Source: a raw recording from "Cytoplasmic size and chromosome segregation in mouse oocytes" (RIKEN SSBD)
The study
The authors artificially halve or double the cytoplasm of mouse oocytes, film controls alongside, and examine how cytoplasmic size relates to the spindle, which forms without centrosomes, and to chromosome behaviour in meiosis I.

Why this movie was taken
It is one recording of many, collected to compare oocytes of different cytoplasmic size. Whether this one is halved, doubled or control was not recorded. It was not chosen for what it shows and may be uneventful. Left panel: confocal fluorescence, a maximum projection of 11 planes 4 µm apart, so depth is lost. No markers are named: green (EGFP channel) is probably spindle microtubules and magenta (mCherry channel) probably chromosomes, both inferred. Right panel: transmitted light, middle plane only. The field is 53 µm (0.119 µm per pixel). There are 162 frames about 5.17 min apart, from 0 to 832 min; the stage at time 0 is not recorded. Jumps of the whole field are probably the microscope re-centring. Images are smoothed, gamma 0.8, with fixed contrast per channel, so a weak channel can show mostly background; bleaching is uncorrected. 35 frames are missing and black.

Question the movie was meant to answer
How do the spindle and chromosomes behave over time in an oocyte of a given cytoplasmic size?

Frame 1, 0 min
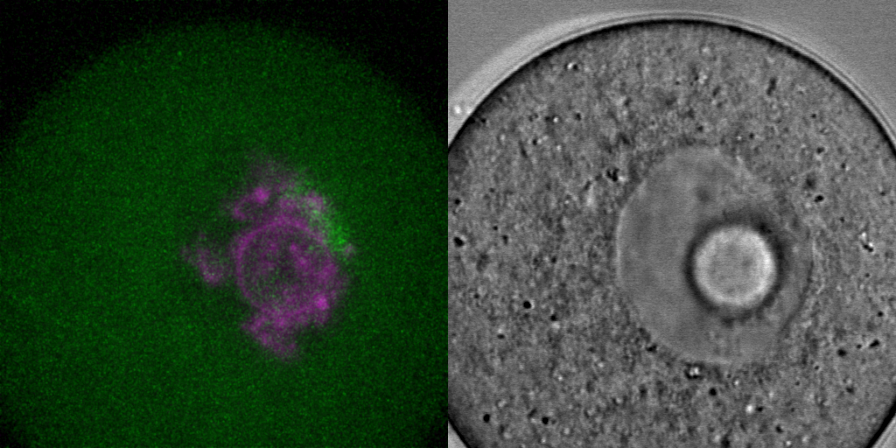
This is a fully grown mouse oocyte, the large cell that must divide very unequally in meiosis I, keeping nearly all its cytoplasm and expelling half of its homologous chromosomes into a small polar body. Mouse oocytes lack centriole-containing centrosomes. After the nucleus, the germinal vesicle, breaks down, acentriolar microtubule-organizing centres (MTOCs) and chromatin-driven assembly build a spindle that gradually becomes bipolar, aligns the bivalents and moves to the cortex. The experiment asks how cytoplasmic volume affects this machinery. The arc of cortex in view implies a diameter near 62 µm if this plane is equatorial; full-sized oocytes are usually 70–80 µm, so this may be a halved cell, but that is a guess.

The oocyte still appears to be in prophase I: the clear germinal vesicle, about 23–26 µm across, excludes granular cytoplasm and holds one prominent nucleolus. Chromatin wraps this nucleolus as a ring with clumps extending outward, the "surrounded" arrangement associated elsewhere with meiotic competence, so individual bivalents are not yet resolved. The probable microtubule marker is diffuse, except for a patch beside the nucleus, probably an MTOC cluster at the envelope. The envelope is less smooth on that side, perhaps because breakdown is near, but no spindle exists yet.

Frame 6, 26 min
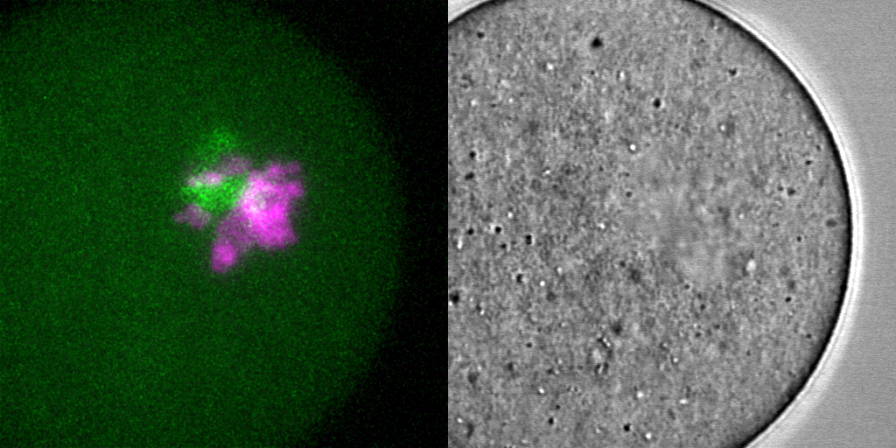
The oocyte has left prophase I arrest: germinal vesicle breakdown occurred in this interval, probably driven by the CDK1–cyclin B activation known to trigger meiotic resumption. The nucleus was still largely bounded at 10 min. By 16 min its envelope was ragged on the nucleolus side, the side already uneven near the MTOC patch, which supports the earlier suspicion of imminent breakdown. The nucleolus shrank from about 10 to 8.5 µm, and by 26 min neither it nor the nuclear boundary is visible; only a faint clearing remains where cytoplasm has mixed in.

The chromatin meanwhile condensed and gathered from a spread of over 20 µm into a brighter, lobed clump about 15 µm across, so bivalents are still not separable. The probable microtubule signal has strengthened beside and among the chromosomes, consistent with MTOCs and chromatin now promoting assembly in shared cytoplasm. This mass is lopsided, with no poles yet: an early stage of spindle formation.

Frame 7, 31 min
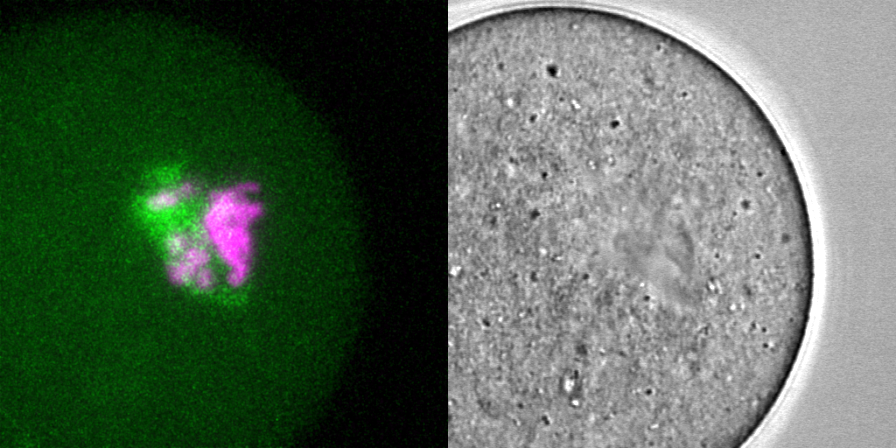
The chromosomes are being rearranged around a growing microtubule mass, probably as new microtubules push between and along the bivalents. The probable microtubule signal has spread from a patch about 8–10 µm across to roughly 16 µm along the side facing the cell interior, reaching past the far end of the chromatin. The chromatin's overall span stays near 15 µm, but it now forms a dense, compact clump on the cortex-facing side and a looser group embedded in microtubules, with a narrow gap between them. This is not anaphase: there are no poles or aligned plate, and the groups are unequal. Because depth is collapsed, rotation of the mass could also have opened part of that gap.

In transmitted light the former nuclear region now has faint contours inside the clearing, probably condensed chromosomes and assembling microtubules that keep organelles out. The mass keeps its distance from the cortex, so migration has not begun.

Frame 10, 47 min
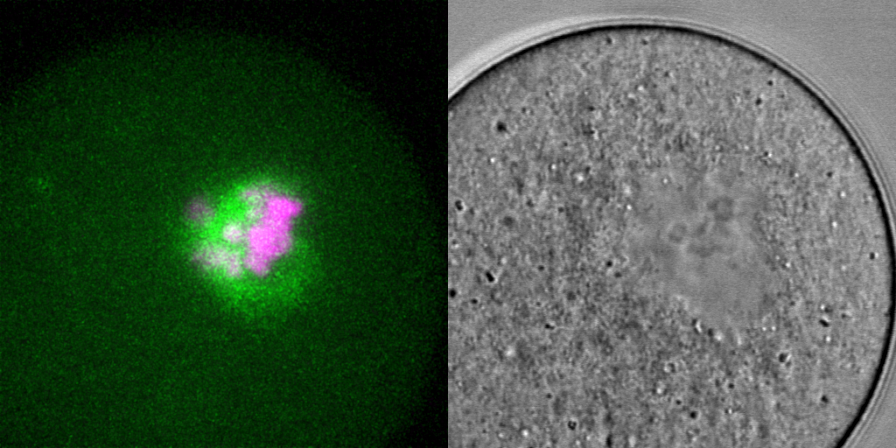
The oocyte is building an apolar ball of microtubules around its chromosomes, the stage that precedes bipolarity in these acentriolar cells. The probable microtubule signal, mostly on the interior side at 31 min, now surrounds the chromatin as a rounded mass roughly 15–18 µm across. It is brightest between the bivalents and fades into a diffuse halo, with no focused poles. In other mouse oocytes, fragmented MTOCs and Ran-GTP made around chromatin drive this growth; both are probably at work here.

The chromosomes are still clumped, but the dense group has shortened from about 13 to 9–10 µm and the gap beside it has largely closed, which supports reorganization rather than segregation. Rounded bodies in the looser group may be individual bivalents or small clusters, matched by ring-like contours in transmitted light. Around them the organelle-poor zone is now sharper, about 17–20 µm wide, probably because the microtubule mass excludes granules. The chromatin lies slightly farther from the nearest cortex, so migration toward it has not started.

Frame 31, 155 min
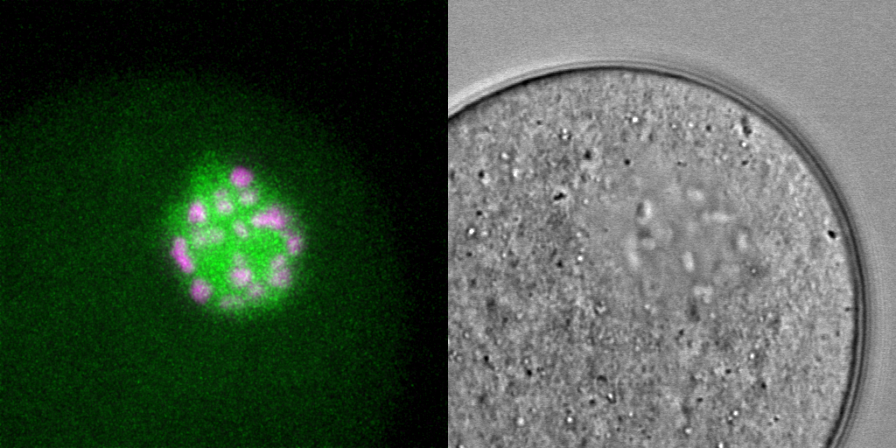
The oocyte has separated its clumped chromosomes and spread them over the microtubule ball, which is now starting to elongate. By 62 min the dense chromatin mass had broken into smaller groups. By 103 min mostly discrete bodies, probably single bivalents or pairs, lay around a microtubule-rich core in a ring about 17 µm across. In other mouse oocytes, chromosomes congress along the surface of the round spindle toward the rim of the future equator before bivalents are stretched (PMC12457643); that is a likely cause here.

At 134 min the core is almost free of chromosomes even in projection. Bivalents covering a whole sphere would overlie it, so this suggests a prometaphase belt seen partly end-on. By 155 min bodies overlie the core again, either because the belt has tilted or because chromosomes are moving inward.

The microtubule mass is now about 16 by 20 µm and tapers beyond the chromosomes at one end, possibly an emerging pole. There is no metaphase plate. The whole assembly has begun to approach the cortex: its centre lay about 22–23 µm from the nearest edge until about 90 min and is roughly 17 µm away at 155 min, while the cell outline stays round. This slow drift precedes a clear bipolar spindle; actin forces are a candidate, but no actin marker is present and only the in-plane distance is visible.

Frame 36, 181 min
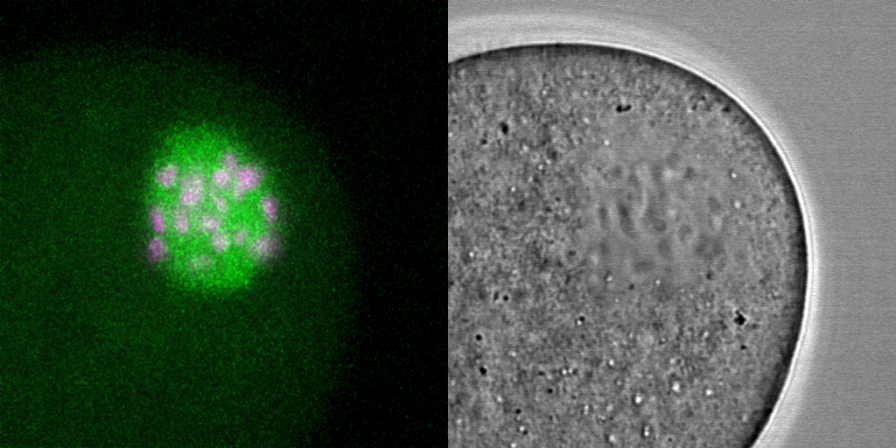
The oocyte is turning its microtubule ball into a bipolar spindle, with chromosomes gathering into a broad central band. At 165–171 min bivalents still reached the end opposite the tapered one. By 181 min both ends are chromosome-free, microtubule-rich caps about 3 µm deep, which supports the earlier guess of an emerging pole. The probable microtubule mass stays near 16 by 20 µm while the chromosome zone shortens along it from about 17 to 14 µm, so this is mainly chromosome rearrangement rather than growth, though a change of tilt could contribute.

In other mouse oocytes, kinesin-5 and outward sorting of MTOCs separate the poles (PMC4501430); both probably act here. The caps are broad, as expected without centrosomes, and the scattered bivalents are still in prometaphase, without a plate. The spindle keeps approaching the cortex, its centre now about 15.5 µm from the nearest edge. That cortex has also become more sharply curved since 155 min, so a change of cell shape may account for part of the approach.

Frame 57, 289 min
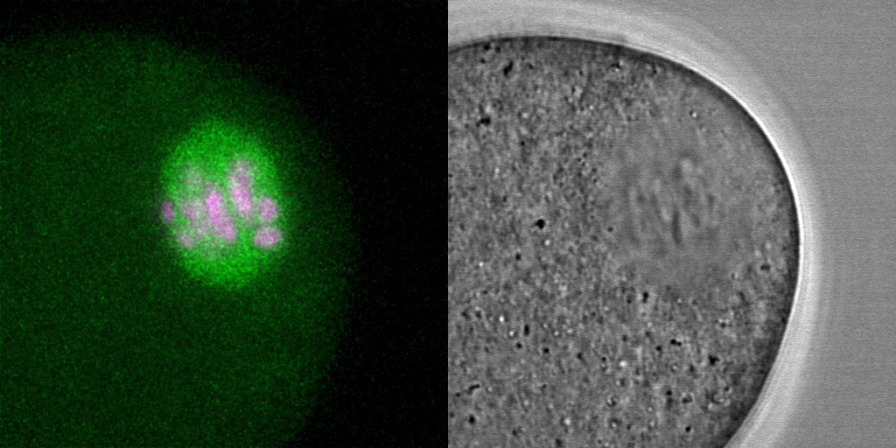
The oocyte is aligning its bivalents, and its spindle has changed from a broad ellipsoid with scattered chromosomes to a clearer bipolar shape. Progress was not steady. At 186–191 min one compact body lay just outside the spindle, beside a pole. At 238–258 min one sat outside the interior-facing side and another at the cortex-facing edge, with little microtubule signal over them, and at 238 min chromosomes still spanned about 15 µm. The end caps described at 181 min were therefore not yet lasting, though tilt may have hidden them. All but one edge body had rejoined the spindle by 269 min; the chromosome band then narrowed to about 11–12 µm by 289 min, while the spindle stayed near 20 µm long, leaving caps about 4 µm deep.

Several chromosomes now look elongated along the pole-to-pole axis, as expected if bivalents are being pulled toward both poles, although overlap could lengthen them. Stabilizing kinetochore attachments probably drive this late gathering; elsewhere they develop slowly over hours after breakdown. Uneven positions still indicate prometaphase.

The spindle centre moved a little nearer the cortex, from about 15.5 to 14 µm by 240 min, then stopped. Over the same time the cortex beside it curved more sharply, so the slow approach has paused and part of it may reflect cell shape.

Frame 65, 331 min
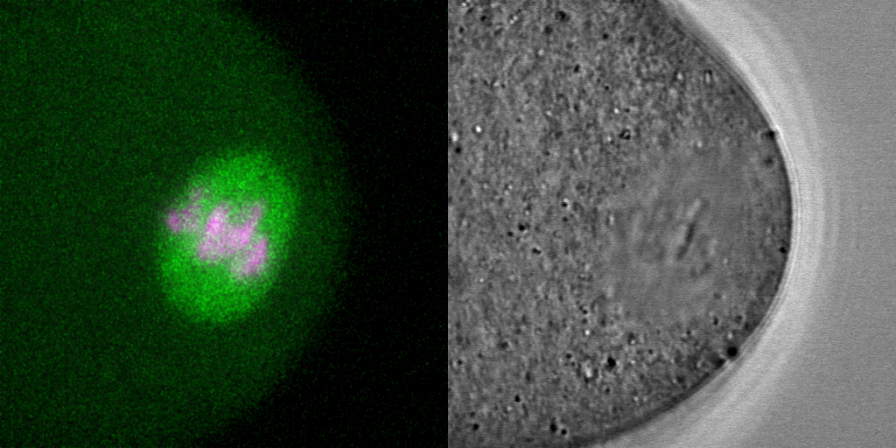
The oocyte is bringing its bivalents toward the spindle equator and now approaches metaphase I, although alignment is incomplete. The chromosome band narrows along the spindle from about 11 to 8–9 µm, while the probable spindle stays near 20 µm long and 15 µm wide, so the chromosome-free caps deepen without clear spindle growth. At 310 min one bivalent still strays toward a pole and by 315 min it has rejoined the band, so congression includes reversals. The central bivalents are stretched pole to pole, probably because their homologous kinetochores pull in opposite directions. A small group remains at the interior-facing edge of the spindle, slightly apart, giving a ragged plate; there is no sign of anaphase.

The spindle axis tilts by roughly 30°, bringing one broad end nearer the cortex. The spindle's position around the cell shifts by a similar amount in the same sense while its centre stays about 14 µm from the cortex, so the whole oocyte probably rotated and the earlier approach has paused.

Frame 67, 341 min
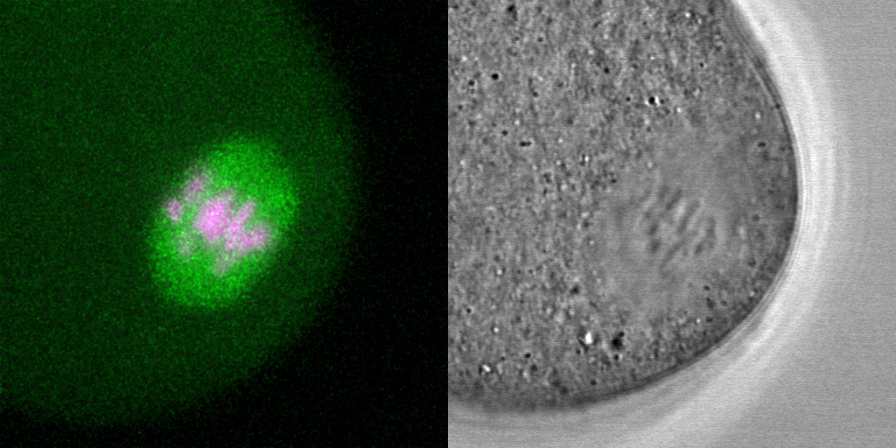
The oocyte is holding its bivalents under pole-to-pole tension, but they have not settled into a tight plate. In transmitted light, a row of parallel rods, each about 2–4 µm long, now lies along the spindle axis within the organelle-poor zone. Because this view is a single plane, it supports the earlier reading that bivalents are truly stretched rather than lengthened by overlap. They probably look sharper because more now lie in focus, and some fainter striations may be microtubule bundles.

Alignment has not advanced. The small group at the interior-facing edge persists, and a faint body on the side of the pole farther from the cortex is visible at 336 and 341 min, so the band spans roughly 10 µm rather than 8. This suggests attachments are still being corrected, although a change of tilt could contribute. The spindle remains near 20 µm long with broad ends. Its axis leans about 10° further while its gap to the nearest side cortex stays near 6 µm, so anaphase has not begun and the approach to the cortex has not resumed.

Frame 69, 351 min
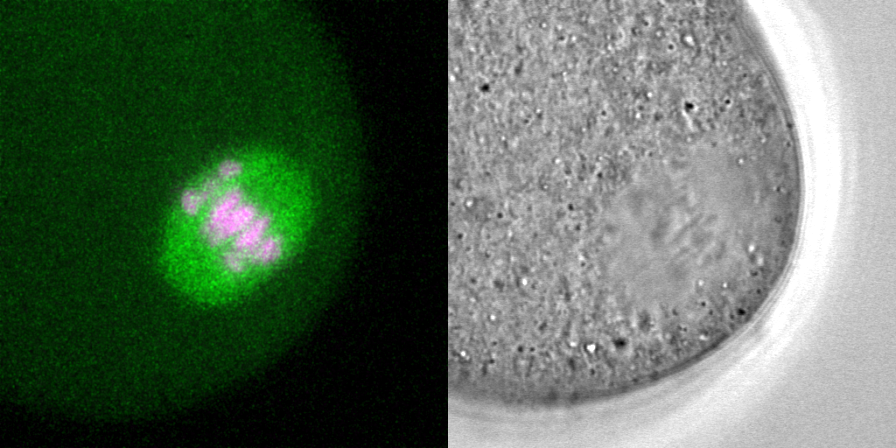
The oocyte is still congressing its bivalents. Most now sit in a denser row across the spindle equator, with several still stretched pole to pole, as expected under bipolar tension. The faint body on the side of the pole farther from the cortex is no longer distinct, so it has probably rejoined the row or been hidden by a change of tilt. The group at the interior-facing edge has opened into two clear bodies with fainter chromatin between them. One lies about 4–5 µm off the equator toward the cortex-nearer pole, so some attachments are probably still being corrected. There is no anaphase separation.

The spindle remains near 20 µm long, and smooth organelle-poor zones now flank the chromosomes on both pole sides. Its axis leans about 10° further, and its gap to the nearest side cortex narrows from roughly 6 to 5 µm while the cell outline barely moves. This could be a renewed approach to the cortex, but a pivot or tilt within the cytoplasm would look similar.

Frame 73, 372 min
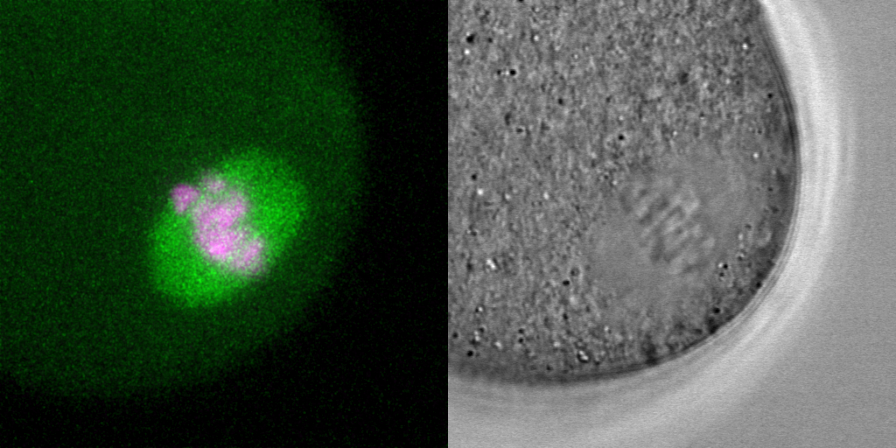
The oocyte is drawing its stray bivalents into a metaphase-like row while keeping homologues joined under tension. The two bodies at the interior-facing edge had come together by 357 min. At 372 min one lies near the equator and a fainter one sits about 2–3 µm toward the cortex-nearer pole, compared with 4–5 µm at 351 min. This supports continuing attachment correction, although tilt may contribute.

In transmitted light, parallel rods roughly 3–4 µm long now form a clearer row about 14 µm across the spindle. They probably represent bivalents stretched by opposing kinetochore forces, with no anaphase gap between them. Their sharpness may partly reflect better focus.

The spindle stays near 20 µm long with broad ends. Its centre fluctuates between about 12 and 15 µm from the nearest cortex over this interval without a consistent trend, so the narrowing at 351 min was probably a pivot or measurement fluctuation and the slow approach to the cortex remains stalled.

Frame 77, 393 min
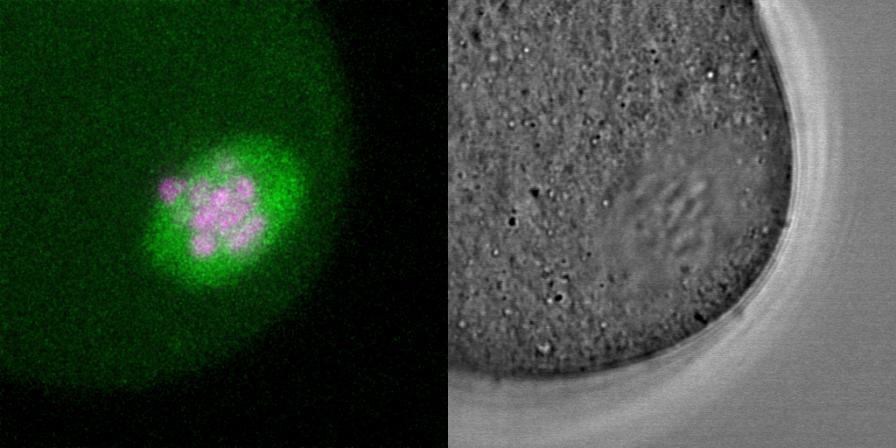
The oocyte is still in late prometaphase, and its chromosome row now looks broader and looser. Through 388 min the bivalents held a row across the spindle, with clear parallel rods about 4–5 µm long, one bending into a loop. Such a loop could be a chiasma-linked bivalent or two neighbours overlapping. Between 388 and 393 min, the chromatin resolved into roughly eight or more rounded bodies spanning about 9–11 µm along the spindle axis, and the rods became shorter and staggered.

The spindle simultaneously looks slightly shorter and rounder, so it has probably tilted, exposing more of the plate's face, though brief loss of alignment could contribute. This is not anaphase: there are no two separating sets and the spindle is not lengthening.

One compact bivalent still sits at the interior-facing margin, about 6 µm off the spindle axis and partly outside the microtubules, probably with weak or uncorrected attachments. The 5 µm gap to the nearest side cortex has barely changed, so the spindle is not approaching further.

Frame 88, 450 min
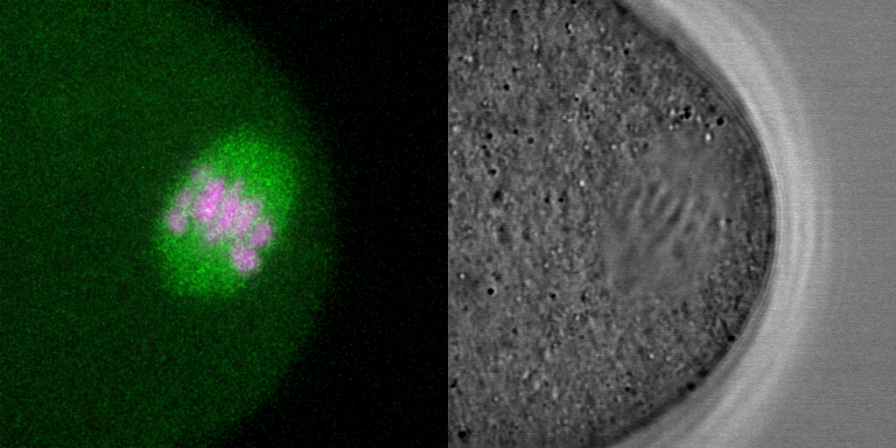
The oocyte has regained a metaphase-like row, with most bivalents again under pole-to-pole tension but still not fully aligned. The loose arrangement persisted at 403 min and tightened from 413 min. By 439 min, clear parallel rods about 4–5 µm long crossed the equator, and both views still show them at 450 min. The main chromosome band has narrowed along the spindle only modestly, from about 9 to 7–8 µm, while the spindle stayed near 20 µm long, which fits a tilt, perhaps with some real congression.

The interior-margin bivalent was just outside the spindle at 419–439 min and is now near its edge, beside another elongated body. At the opposite margin, a body lies about 4–5 µm off the equator, toward the pole farther from the cortex. Attachments are probably still being corrected, and checkpoint signalling may be restraining anaphase, of which there is no sign.

The spindle and its position around the cell turn in the same sense, so the oocyte probably rotated. The spindle centre stays about 12–13 µm from the cortex, so its approach remains stalled.

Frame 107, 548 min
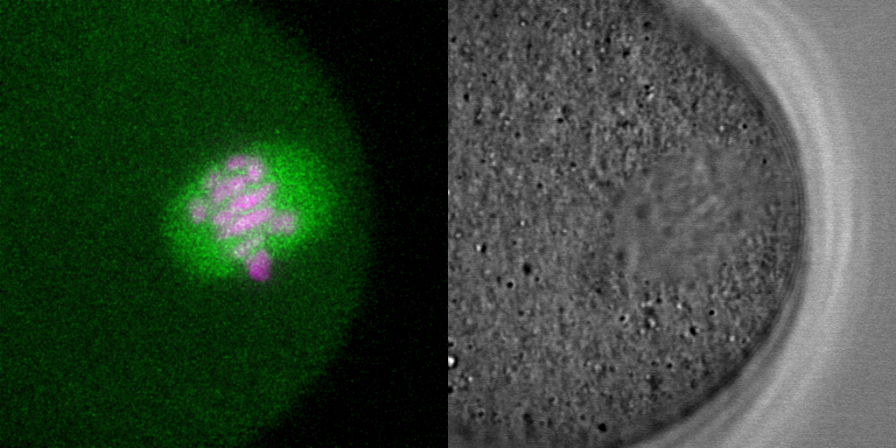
The oocyte has swung its spindle until one pole points toward the cortex, the orientation in which mouse spindles usually migrate. This was the second swing of the interval. At 476–491 min the axis already lay within about 20–35° of the nearest cortex, when the spindle looked some 2 µm shorter and rounder, so tilt out of the plane contributed. By 512–522 min it had fallen back to about 50°. It then turned roughly 35°, mostly after 522 min, and now lies within about 25° of the nearest cortex. The leading pole is about 3 µm from the cortex, but the spindle centre remains 12–13 µm away, so this is mainly pivoting. Actin forces probably contribute, although whole-cell rotation could account for part of it.

The row loosened at 460–481 min, then elongated bivalents returned. By 548 min the central ones, about 5–6 µm long, again span the equator, while single bodies lie several micrometres toward each pole, so this is not anaphase.

From 460 min one compact body about 3 µm across sits just beyond the spindle's side, near the end of the row, almost without microtubule signal. Projection would have included overlying microtubules, so it is truly outside the dense spindle. It is probably a poorly attached bivalent, perhaps the misaligned body seen at that margin at 450 min.

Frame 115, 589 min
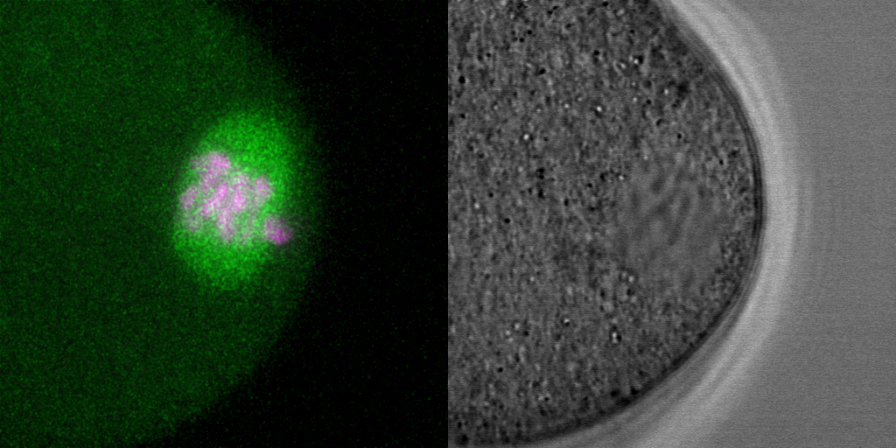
The oocyte has turned its spindle broadside to the cortex, undoing the pole-first orientation at 548 min, so that swing was not a commitment to migrate pole-first. The axis held nearly steady to 574 min, then turned about 50° by 589 min. The bivalents and the rods in transmitted light turned with it, so the spindle moved as a unit. Rotation of the whole oocyte alone should preserve the spindle's angle to the nearest cortex, which instead changed from about 40° to 80°, so a pivot within the cytoplasm is likely, perhaps from uneven actin forces, though out-of-plane tilt may contribute.

The spindle centre also approached the cortex, from about 12 to 10 µm, a second step toward it after a long plateau. The turn brings the spindle's narrow side to face the cortex, which leaves room for its centre to come closer.

A body nearer the interior pole through 574 min lies closer to the main band by 584 min, probably recongressing. The compact bivalent persists at the row's end, now facing the cortex; it partly overlapped microtubule signal at 553 min, so contact may be intermittent. Parallel, elongated bivalents without two separating sets still indicate no anaphase.

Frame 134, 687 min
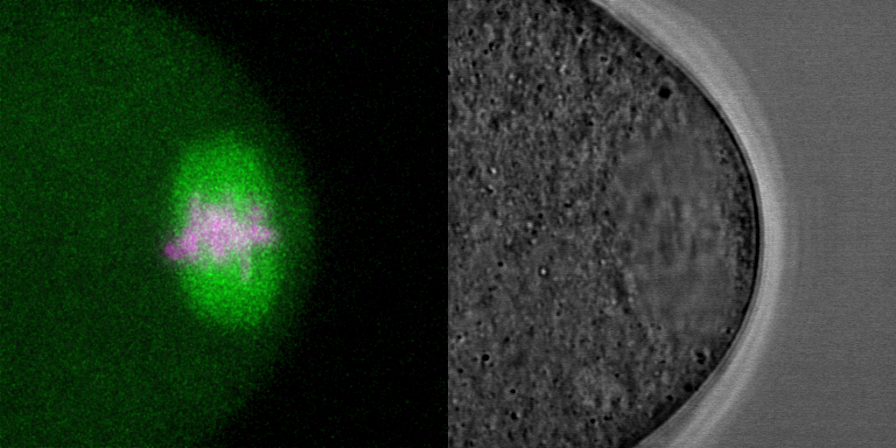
The oocyte has consolidated its bivalents into a metaphase-like plate, but the plate is still imperfect. The main chromosome band narrows along the spindle from about 11 to 9 µm, mostly by 656 min. The spindle now measures about 23 µm by 13–14 µm; most of its slight lengthening appears by 605 min, so a loss of tilt probably contributes.

The compact body stays outside the cortex-facing side through 656–667 min. From 672 min it stands close against the end of the row, and at 687 min it is dimmer and only a short stub projects. It may have gained kinetochore microtubules, though a roll about the spindle's long axis or a change in depth could look similar. Another body now protrudes beyond the interior-facing side, and a thin strand of chromatin extends toward one pole. Such errors could keep checkpoint signalling active about 11 hours after breakdown; no anaphase is visible.

The spindle remains nearly parallel to the cortex, its centre holding at 10–11 µm. The approach seen at 589 min has therefore lasted but has not gone further.

